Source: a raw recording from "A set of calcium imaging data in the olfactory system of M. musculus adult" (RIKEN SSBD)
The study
The authors use in vivo two-photon GCaMP imaging at several levels of the adult mouse olfactory system (sensory neurons, their axon terminals in glomeruli, mitral/tufted cells) to compare activity during nasal airflow with activity during odors.

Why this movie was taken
It is one of a series of short scans of the dorsal olfactory bulb in a living, anesthetized mouse, showing mitral/tufted cell dendrites in glomeruli. The indicator is GCaMP3 (brighter when calcium rises); the genotype is not given. No odor is listed and sniff times are unknown. Both panels show the same 509 x 509 µm field, 1.99 µm per pixel. Left: fluorescence, gray, lightly smoothed. Right: dF/F after 5 µm blur; black no change, red +12%, yellow +32%, white +60% or more, blue -10%, cyan -20%. There are only 3 frames, 0.429 s apart (0.0 to 0.9 s). The baseline is the mean of these same frames, so a rise in one forces a relative fall in another. Lines are scanned in sequence, too slowly to resolve sniffs; flicker or banding may be aliasing. Motion, bleaching and detector offset are not corrected.

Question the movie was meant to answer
Without a listed odor, does fluorescence in the glomerular layer change between frames, and if so, where?

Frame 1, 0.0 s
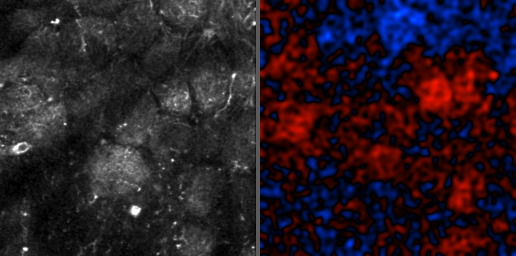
Each rounded, finely textured patch here is a glomerulus of the dorsal olfactory bulb, where axons of sensory neurons expressing the same odorant receptor converge and release glutamate onto the apical tufts of mitral and tufted cells. GCaMP3 in those tufts brightens as synaptic excitation and back-propagating spikes let calcium in, so each glomerulus reports on its own receptor channel. The patches are roughly 50–120 µm across. Darker gaps between them probably hold unlabelled juxtaglomerular cells and vessels, and a bright ring with a dark centre at the left is probably a labelled cell body whose nucleus excludes the indicator.

In other work, sensory neurons respond to airflow pressure as well as to odors, so breathing alone can drive glomeruli. With no odor listed, this scan asks whether they fluctuate anyway.

Calcium signal is already uneven: a compact glomerulus right of centre, its neighbour, and others to the left and below sit modestly above their three-frame means, with shapes that follow glomerular outlines. That favours tuft activity over pure noise, perhaps the tail of an earlier inhalation. The top of the field is below its mean in a broad band crossing glomerular borders; since lines are scanned in sequence, this could be timing or an artifact as easily as later activation.

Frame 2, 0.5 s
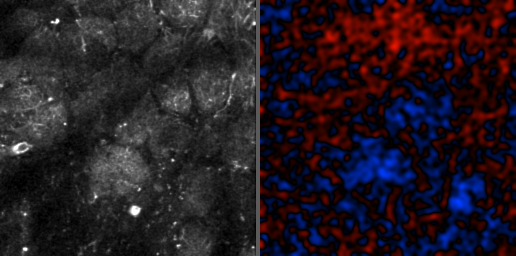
Over this interval tuft calcium rises in some receptor channels and falls in others. The largest change is a rise: a large glomerulus in the upper field brightens by about a fifth, from well below its mean to well above it. Its upper-field neighbours rise by roughly 10%, so a broad band gains signal but one channel gains most. Airflow-driven sensory input reaching those tufts is possible. A field-wide rise sampled line by line, or a focus shift, could produce the band, but would less readily single out one glomerulus.

Meanwhile the compact glomerulus right of centre loses about 14% and drops slightly below its mean, as do the large glomerulus below centre (about 8%) and the one at lower right (about 12%). The left glomerulus and the compact one's right-hand neighbour lose only about 5–6% and return to near their means. The compact glomerulus and its neighbour lie on the same scan lines, so line timing cannot explain why one falls more than the other. Their excitation has probably eased to different degrees; GCaMP3 decays within a few hundred milliseconds in other work, fast enough to follow that.

Bleaching would not produce opposing changes, and cell bodies and dendrites keep their positions, making sideways motion an unlikely cause.

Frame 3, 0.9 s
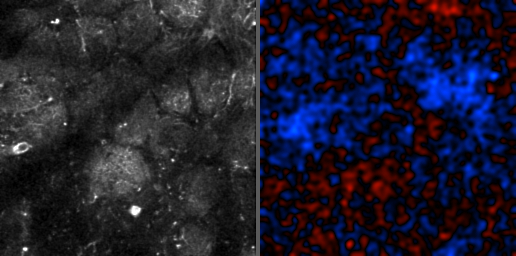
Tuft calcium is lower again in the compact glomerulus right of centre, its right-hand neighbour and the left glomerulus, now about 7–10% below their means. Simple clearance after one earlier burst does not fit all three: the compact glomerulus falls less than before (about 7%), but its neighbour and the left one fall more (about 11% and 10%). Their excitation probably fell again, or the scan caught a different phase of a repeating input. Bleaching is a weak explanation, because labelled tissue beside the neighbour, on the same lines, stays within about 1%.

The large glomerulus below centre rebounds by about 7% to slightly above its mean, and the lower-right one recovers partly. The glomerulus at the top edge keeps rising, by about 7%, to its highest level, while the upper glomeruli just below it lose about 7–14%. A fresh volley of airflow-driven input could explain the rises.

Faster scans in this series, also without a listed odor, show glomeruli cycling near 2.9 Hz. If this mouse did the same, more than one cycle passed between frames, and one shared rhythm read line by line could look like a fall in one glomerulus and a dip and rebound in another. It would not explain why the compact glomerulus changes far more than tissue on the same lines. Fluorescence does change without a listed odor, but three frames cannot time it or tie it to sniffs.

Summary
In the olfactory bulb, sensory neurons sharing one receptor converge on one glomerulus and excite the apical tufts of its mitral and tufted cells. Calcium entering those tufts brightens GCaMP3, so each glomerulus reports on one receptor channel. Other work shows that sensory neurons also detect mechanical stimuli such as airflow [PMC12506969], and that mitral/tufted cells fire in time with breathing without odor [PMC5179112].

At 0.0 s, tuft calcium was above the three-frame mean in a compact glomerulus right of centre (about 13%), its right-hand neighbour, and glomeruli at the left, below centre and lower right, while the upper field was low. By 0.5 s the compact, below-centre and lower-right glomeruli had fallen below their means, and the upper field had risen, most in one large glomerulus (about a fifth). By 0.9 s the compact glomerulus, its neighbour and the left one were lower still. The below-centre glomerulus had rebounded, the lower-right one had partly recovered, and the top-edge one had kept rising while those just below it fell. Changing excitation probably explains these courses; clearance after a single earlier burst does not fit them all.

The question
The movie answers this partly. Fluorescence does change without a listed odor, by roughly 5–13% around the mean. The clearest changes follow glomeruli: the compact one loses about 20% from 0.0 to 0.9 s and its neighbour about 16%, while a darker gap on the same lines loses about 5% and labelled tissue beyond the neighbour stays within about 1%. The left, below-centre and lower-right glomeruli also change. The upper field is low at 0.0 s and high at 0.5 s; at 0.9 s its top strip holds near or above its mean and its lower part is low.

Differences along the same lines favour tuft activity over scan banding or bleaching, but the cause is unproven. Faster scans in this series cycle near 2.9 Hz, so more than one cycle may fall between these frames, and a focus shift could contribute. With a baseline made from three frames and no sniff record, the movie cannot show that airflow caused the changes.

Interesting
1. The compact glomerulus and its right-hand neighbour share scan lines but fall differently: the compact one loses about two thirds of its total drop by 0.5 s, the neighbour only about a third. Their receptor channels might differ in airflow sensitivity or breathing phase. Confidence is moderate for the difference and low for its cause. The below-centre glomerulus's dip and rebound is weaker evidence, because line timing could mimic it. Fast imaging with recorded respiration, then naris occlusion, would test it.

2. The bright tip of a thin process beside that neighbour dims by about a quarter between 0.0 and 0.9 s, and the process's lower stretch dims too, while the stretch between them brightens. This mixed pattern fits a process tilting slightly through focus better than calcium falling along it. Confidence is moderate for the changes and low to moderate for focus. Rapid volume imaging with a calcium-insensitive red marker would separate them.

3. The ring-like cell at the left appears to exclude indicator from its nucleus, whereas the compact bright body below the large glomerulus looks filled. In other work, nuclear filling accompanies GCaMP overexpression and abnormal calcium handling [PMC9699699]. Confidence is low, since the bright body is saturated in part of its area and focal plane could also explain it. A z-stack, nuclear stain and evoked responses would test it.

